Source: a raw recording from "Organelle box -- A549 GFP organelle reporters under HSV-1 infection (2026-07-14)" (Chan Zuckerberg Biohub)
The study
Live A549 human lung adenocarcinoma cells, each well carrying one GFP-tagged organelle marker, are left uninfected or given mCherry-tagged herpes simplex virus 1 (HSV-1) at MOI 3, and imaged on a spinning-disk confocal every 3 h.

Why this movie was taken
It is one of 32 infected fields for this marker (wells C5, D5); 18 uninfected fields (A5, B5) are the controls. It was not chosen for what it shows and may be uneventful. Four panels show one field: top left, GFP-tagged PNPLA2 (a marker for lipid droplets), a maximum projection that may not span the whole cell depth; top right, label-free phase, one plane; bottom left, the virus's mCherry, which fills infected cells, one plane; bottom right, Hoechst (DNA), one plane. There are 6 frames, at 0, 3, 6, 9, 12 and 15 h after virus was added; 0.351 µm per pixel. Fluorescence is reduced in size and shown with gamma 0.7 and fixed contrast; the brightest parts can saturate. Bleaching, drift and focus are not corrected. Cells can move, divide or detach unseen between frames. Fields of one well may overlap.

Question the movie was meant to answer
Do the PNPLA2 signal, cell shape, viral mCherry and DNA stain change over 15 h after virus is added, and if so when and in which cells?

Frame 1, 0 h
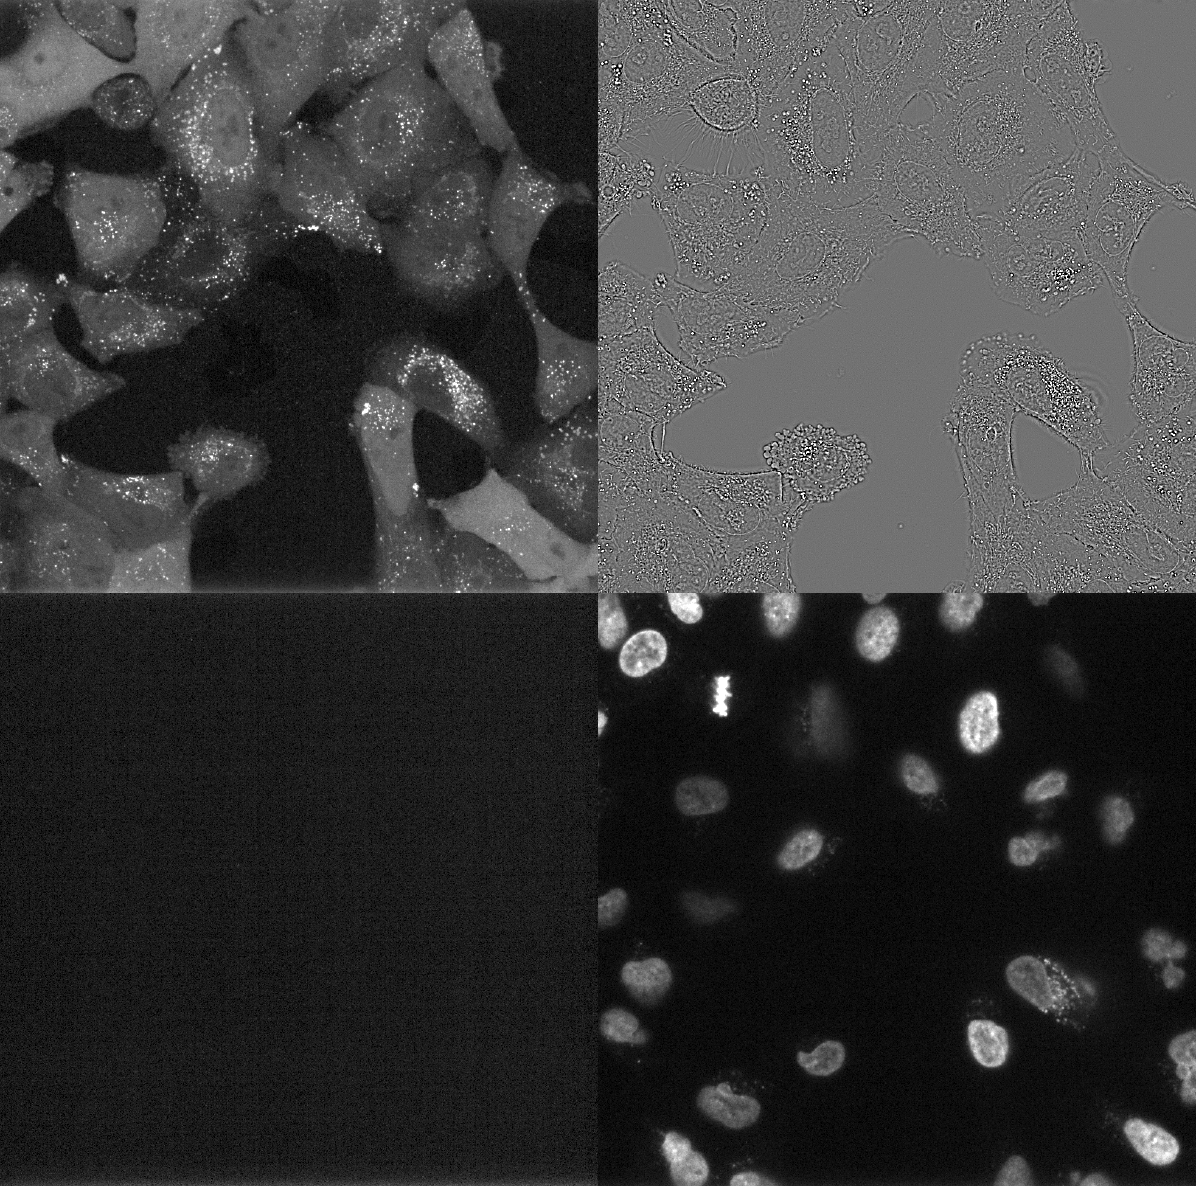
These A549 lung adenocarcinoma cells store neutral fat in lipid droplets, and PNPLA2 (ATGL) is the lipase that starts breaking it down by cutting a fatty acid from triglyceride at the droplet surface. The tagged enzyme appears both as bright puncta, probably droplets, often clustered beside the nucleus, and as a diffuse cytoplasmic pool. Cells differ widely in both: some hold dense perinuclear clusters, while others are mostly diffuse with few puncta, so each cell is best compared with itself later.

HSV-1 has just been added. From other work, its capsids travel to the nucleus, where viral genes are expressed and DNA replicates, remodelling host chromatin and often making cells round up. The movie asks whether PNPLA2 changes along with this. The mCherry panel is only background, so no cell is yet visibly expressing the viral reporter, which does not rule out particles already bound or entering.

Most cells are spread and joined in a loose sheet around open gaps. One rounded cell is in metaphase, its chromosomes in a compact plate and retraction fibres holding it to the substrate, so the culture is cycling. Several nuclei are lobed, and one isolated cell has a knobbly, blebbed edge: variation present before viral expression. Hoechst puncta beside some nuclei are possibly dye trapped in lysosomes.

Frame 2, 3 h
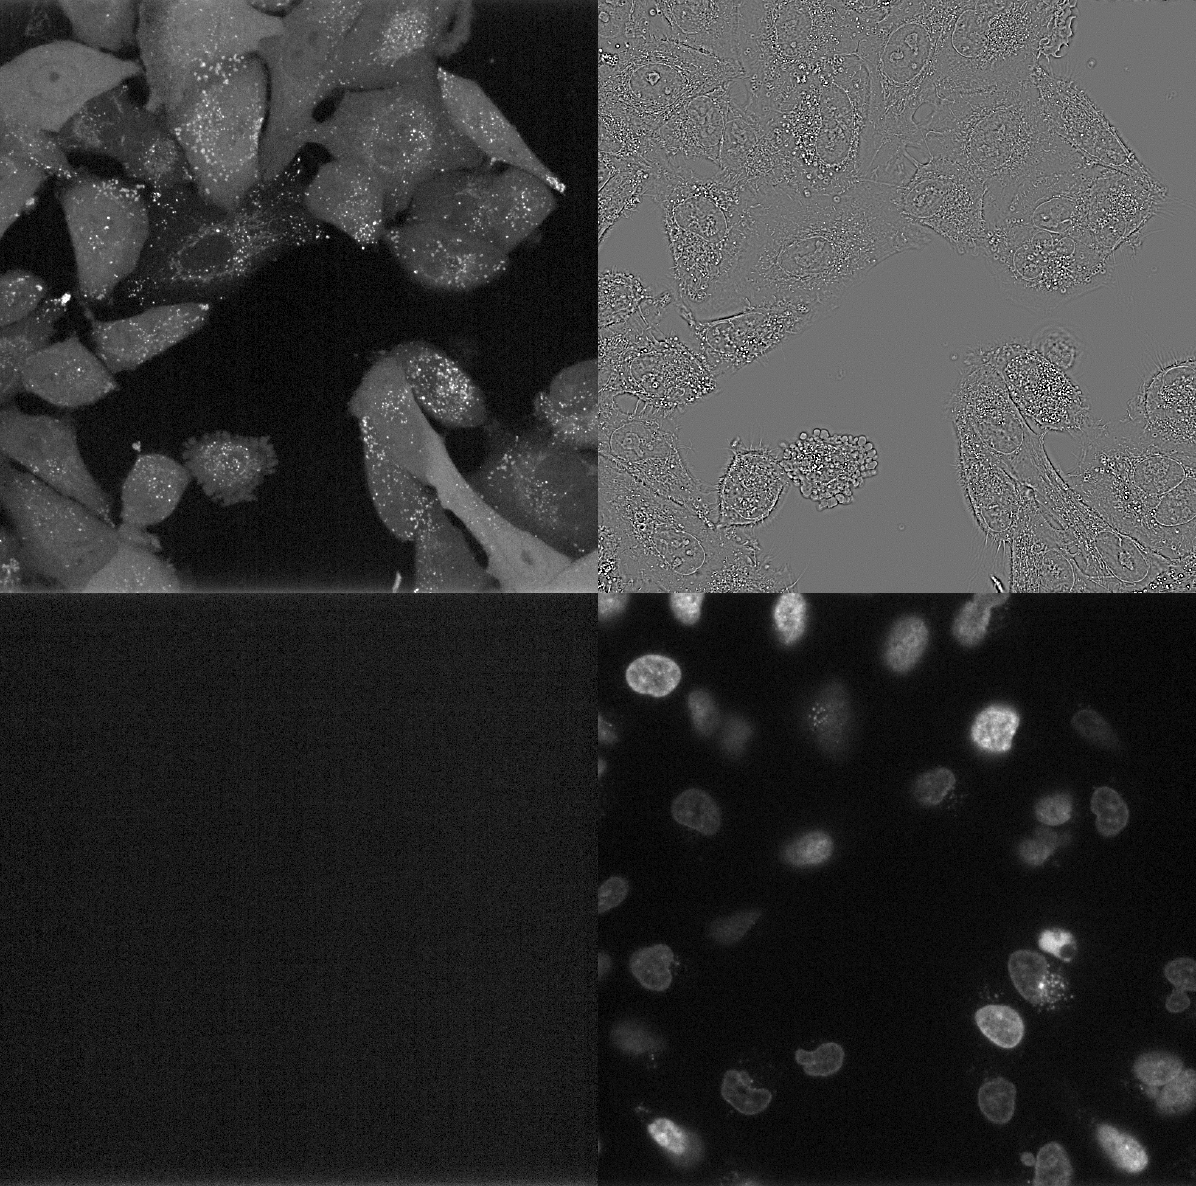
The metaphase cell has apparently finished mitosis: where its chromosome plate lay, two smaller, dim nuclei now sit side by side in cells spread flat again. Division therefore went ahead after virus was added. No cell shows viral mCherry above background. Infection may be at entry or early gene expression, with too little reporter to detect.

Several cells have drawn in. One beside the blebbed cell has become compact and rounded, and the thin cell bridge along the right-hand gap has broken. This could be early cytoskeletal change from infection, but ordinary migration or handling stress would look similar. The blebbed cell has larger blebs yet keeps its indented nucleus, so it is not clearly dying.

Next to the droplet-rich cell, a small round body holds dense, vacuolated DNA and little PNPLA2 signal. It is probably a dying cell, and perhaps the blurred, DNA-containing body that already lay out of focus beside this cell at 0 h, so its death need not be a response to virus. PNPLA2 still marks puncta in most cells, with no shared loss or gain. Many nuclei stain more faintly, though focus or bleaching could explain that.

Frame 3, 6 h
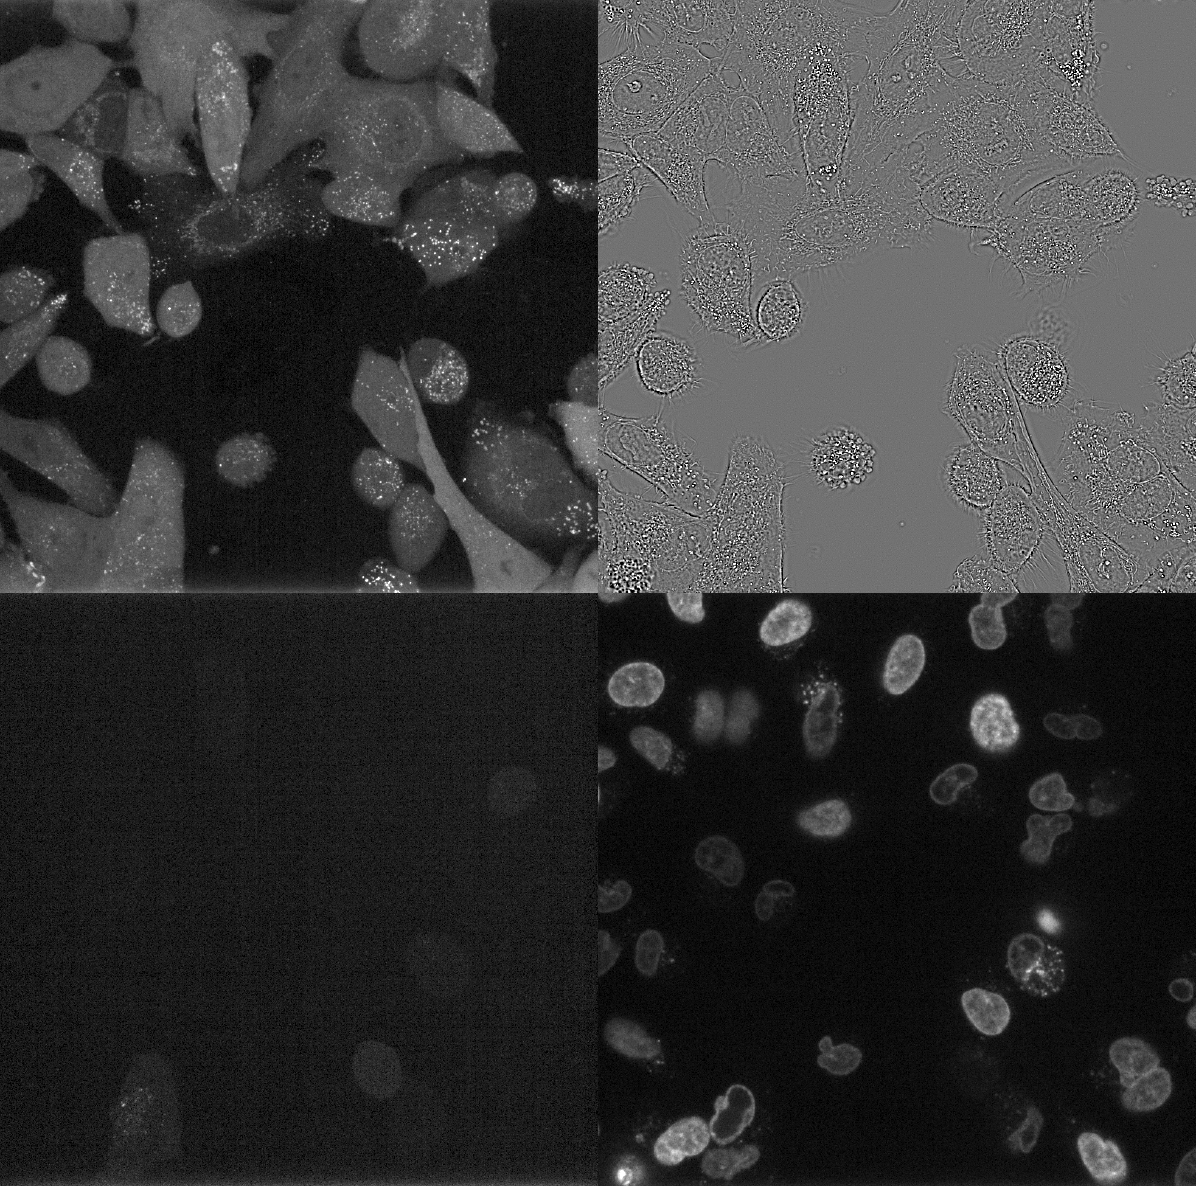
Viral gene expression has become detectable in a minority of cells: weak mCherry appears in three rounded cells, including the droplet-rich one, and in one still-spread cell along the lower edge, where part of it is already in fine puncta, with a trace in a spindle-shaped cell. Infection is therefore unsynchronised, or cells differ in how fast they make the reporter; in Vero cells, reporter onset varied by more than 3 h even at MOI 5 (PMC5671993).

Chromatin is also reorganising. The spread mCherry-positive cell has a Hoechst rim around a dim nuclear interior, and the spindle and droplet-rich cells look similar. In other HSV-1 infections, growing viral replication compartments push host chromatin outward (PMC6832731), which is probably happening here. Some cells with rimmed nuclei lack visible mCherry, perhaps because the reporter is still too weak.

More cells have rounded, several without mCherry, and cells now cover about 54% of the field against 64% at 0 h. Uninfected fields held or gained cover over the same 6 h, so this retraction is probably tied to infection and precedes visible reporter in many cells. The compact neighbour of the blebbed cell apparently respread into the positive cell, so its earlier retraction was reversible. PNPLA2 puncta persist in positive cells, crowded beside the nucleus in the droplet-rich one, with no shared change following infection.

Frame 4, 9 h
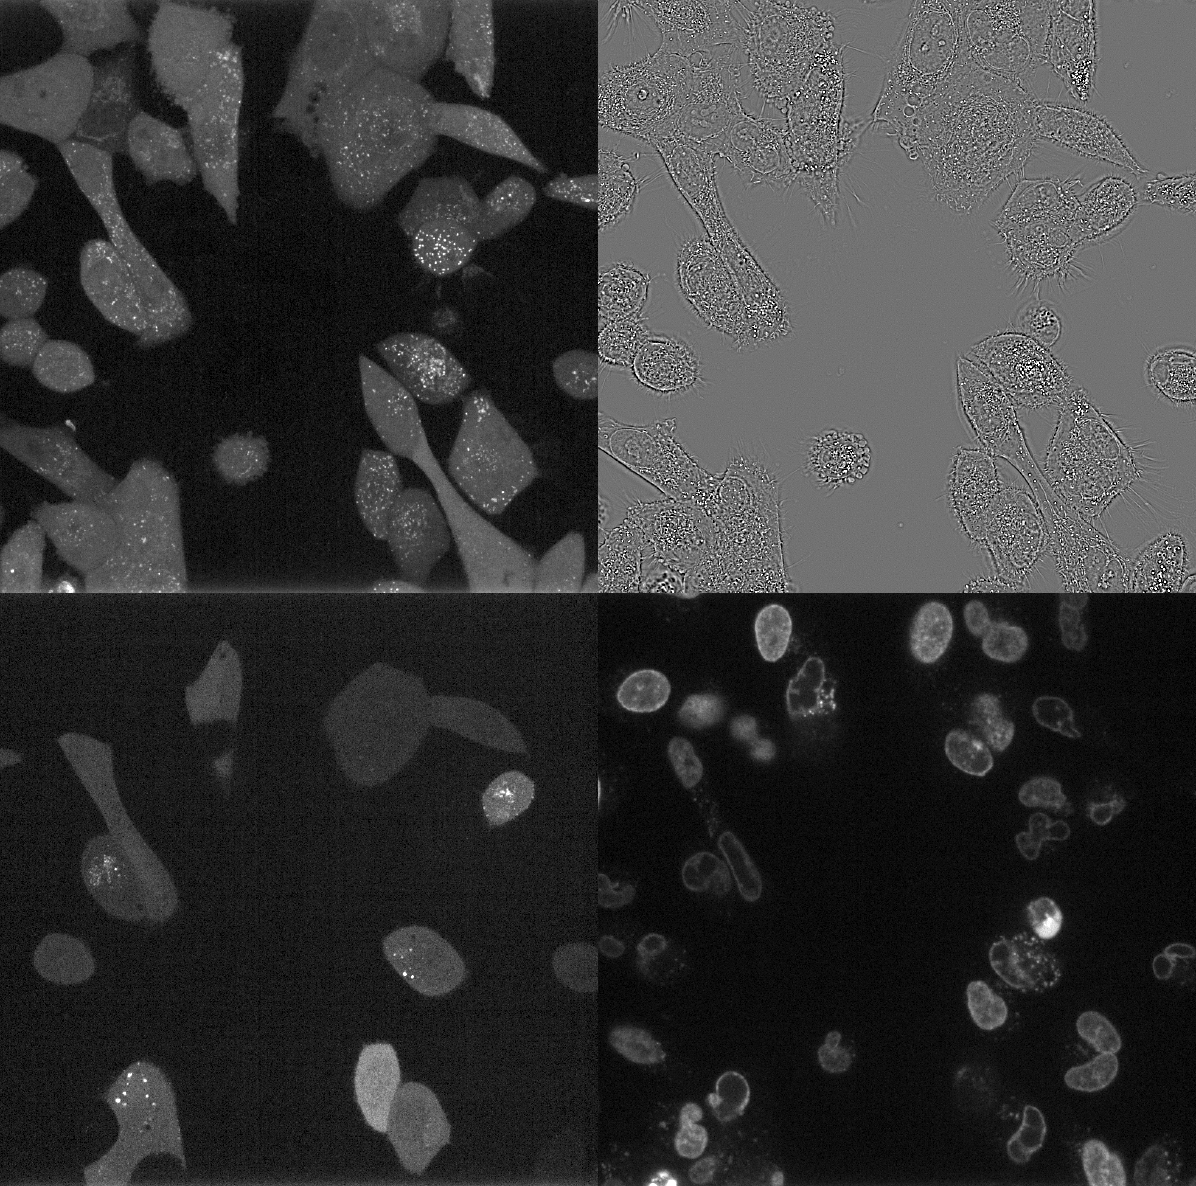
Viral gene expression is spreading through the field: about a dozen cells now contain mCherry, against a few weak ones at 6 h. Positive cells differ widely in brightness, as expected if they received different doses or began expression at different times; second-round infection cannot be excluded. mCherry puncta now appear in several cells, perhaps viral protein assemblies or reporter caught in lysosomes.

Some infected cells have apparently fused. At 6 h a small, PNPLA2-brighter cell with a bean-shaped, rimmed nucleus lay against the large spread cell; now its boundary is gone, two nuclei lie together, and mCherry and diffuse PNPLA2 are even throughout. A long mCherry-filled body likewise spans two nuclei, one filled and one hollow, where separate cells stood. HSV-1 surface glycoproteins can drive such fusion (PMC8472851), though close overlap between frames is not excluded.

Nuclear remodelling is advancing: the spindle-shaped cell's nucleus is angular, its Hoechst drawn into a sharp rim around a nearly empty interior, supporting host-chromatin displacement.

The droplet-rich infected cell has partly spread again, whereas the large cell or pair near the right-hand edge has contracted onto retraction fibres without visible mCherry. The central spread cell has left its place, by retraction, migration or detachment. PNPLA2 puncta persist in positive cells, and the tightest new cluster lies in that contracted, mCherry-negative cell, so crowding may reflect shape more than infection.

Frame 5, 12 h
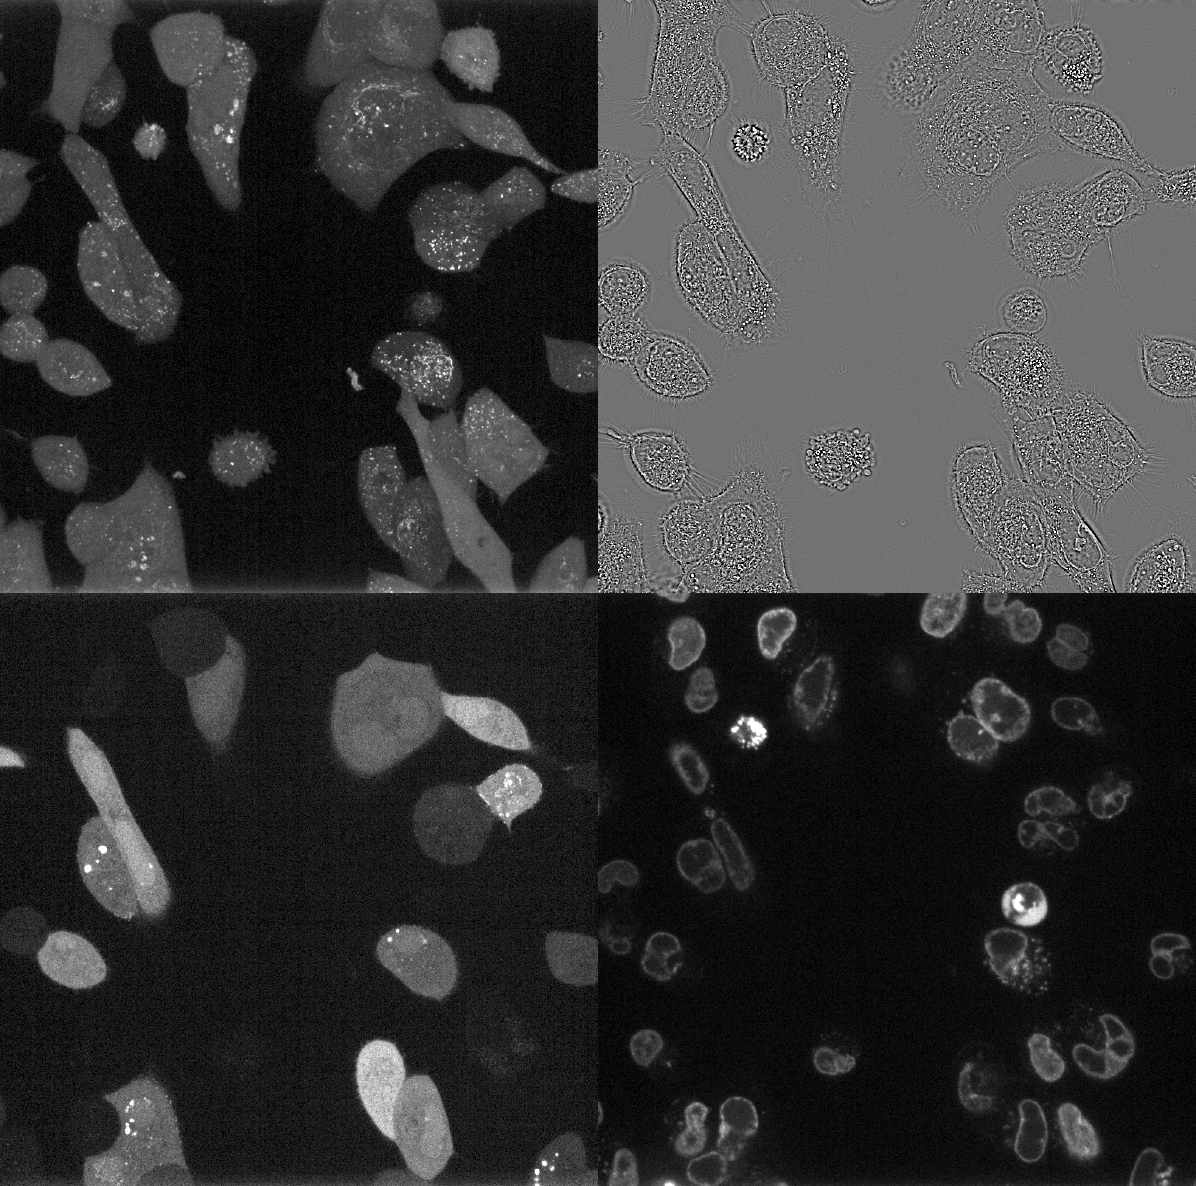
Viral gene expression is now accelerating within cells already infected and reaching new ones. The elongated cell and the spindle cell beside the large spread cell, both faint at 9 h, have brightened strongly, and a few previously negative cells show weak mCherry, including the contracted pair near the right-hand edge. In one oval cell, fine mCherry puncta have given way to a few large ones, probably by coalescence or sorting into lysosomes.

Both nuclei of the large spread cell and both of the elongated cell are now hollow and rimmed, and mCherry has become enriched over them, so the reporter probably enters the space vacated by host chromatin. Chromatin can remodel before the reporter is clear: in the lower-right cluster, two filled nuclear profiles have become hollow chambers, yet that cell has barely detectable mCherry.

The contracted pair's tight PNPLA2 cluster has loosened, while puncta in the large infected cell have gathered into perinuclear streaks: droplets rearrange, but in no common direction.

An mCherry-negative cell at upper left has apparently shrunk into a granular body with dense, clumped DNA, probably dying. It sits where one apparent daughter of the 0 h metaphase cell lay, still spread, at 9 h, so that daughter has probably died; its presumed sister now has a trace of mCherry.

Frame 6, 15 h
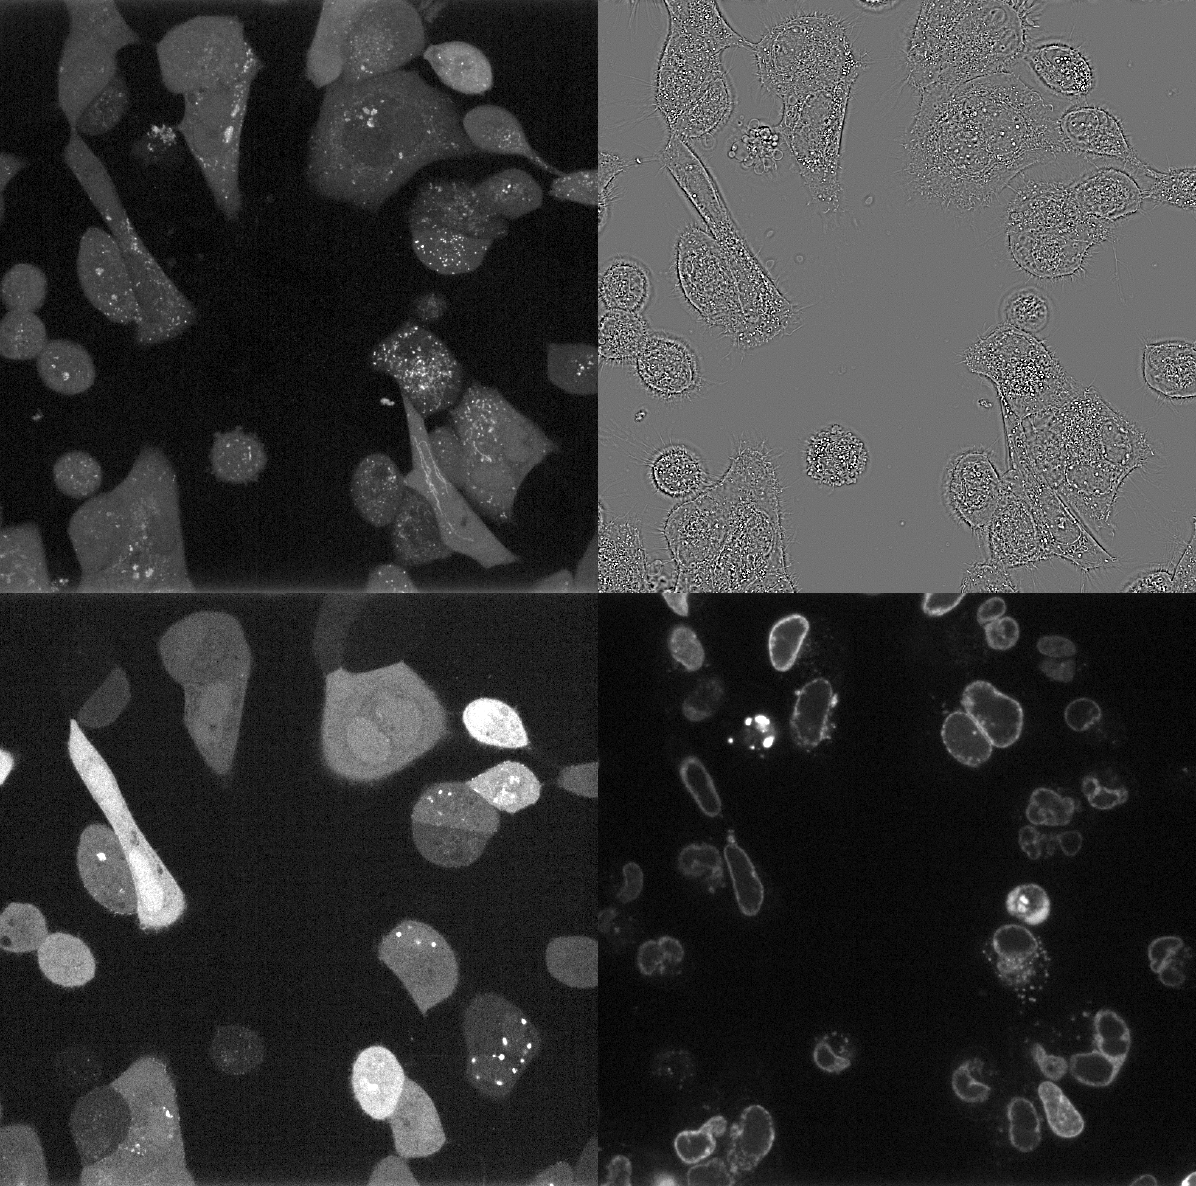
Viral expression now involves most cells and is still rising in several. The elongated and spindle cells have brightened strongly, and the small round cell at the left edge has turned clearly positive. mCherry stays enriched over the hollow, Hoechst-rimmed nuclei of the elongated and large spread cells, each of which keeps two nuclei in one evenly filled body, as expected of fused cells. The lower-right cell whose chambers hollowed by 12 h has since gained bright mCherry puncta, supporting chromatin remodelling ahead of visible reporter. The contracted pair keeps a sharp border with a different mCherry level on each side, so those two cells have not fused.

The granular, mCherry-negative body now holds separate dense DNA globules, supporting apoptosis-like death of the presumed daughter, though its cause is unknown; the sister's mCherry has risen.

PNPLA2 streaks in the large infected cell have given way to a compact cluster, while a narrow cell that is still mCherry-negative, with a filled nucleus, has gained long PNPLA2 lines. Over 15 h cells have drawn in from about 64% to 37% of the field, whereas uninfected fields filled in, so retraction is a response to infection at the level of the culture even though single cells vary. PNPLA2 shows no uniform response.

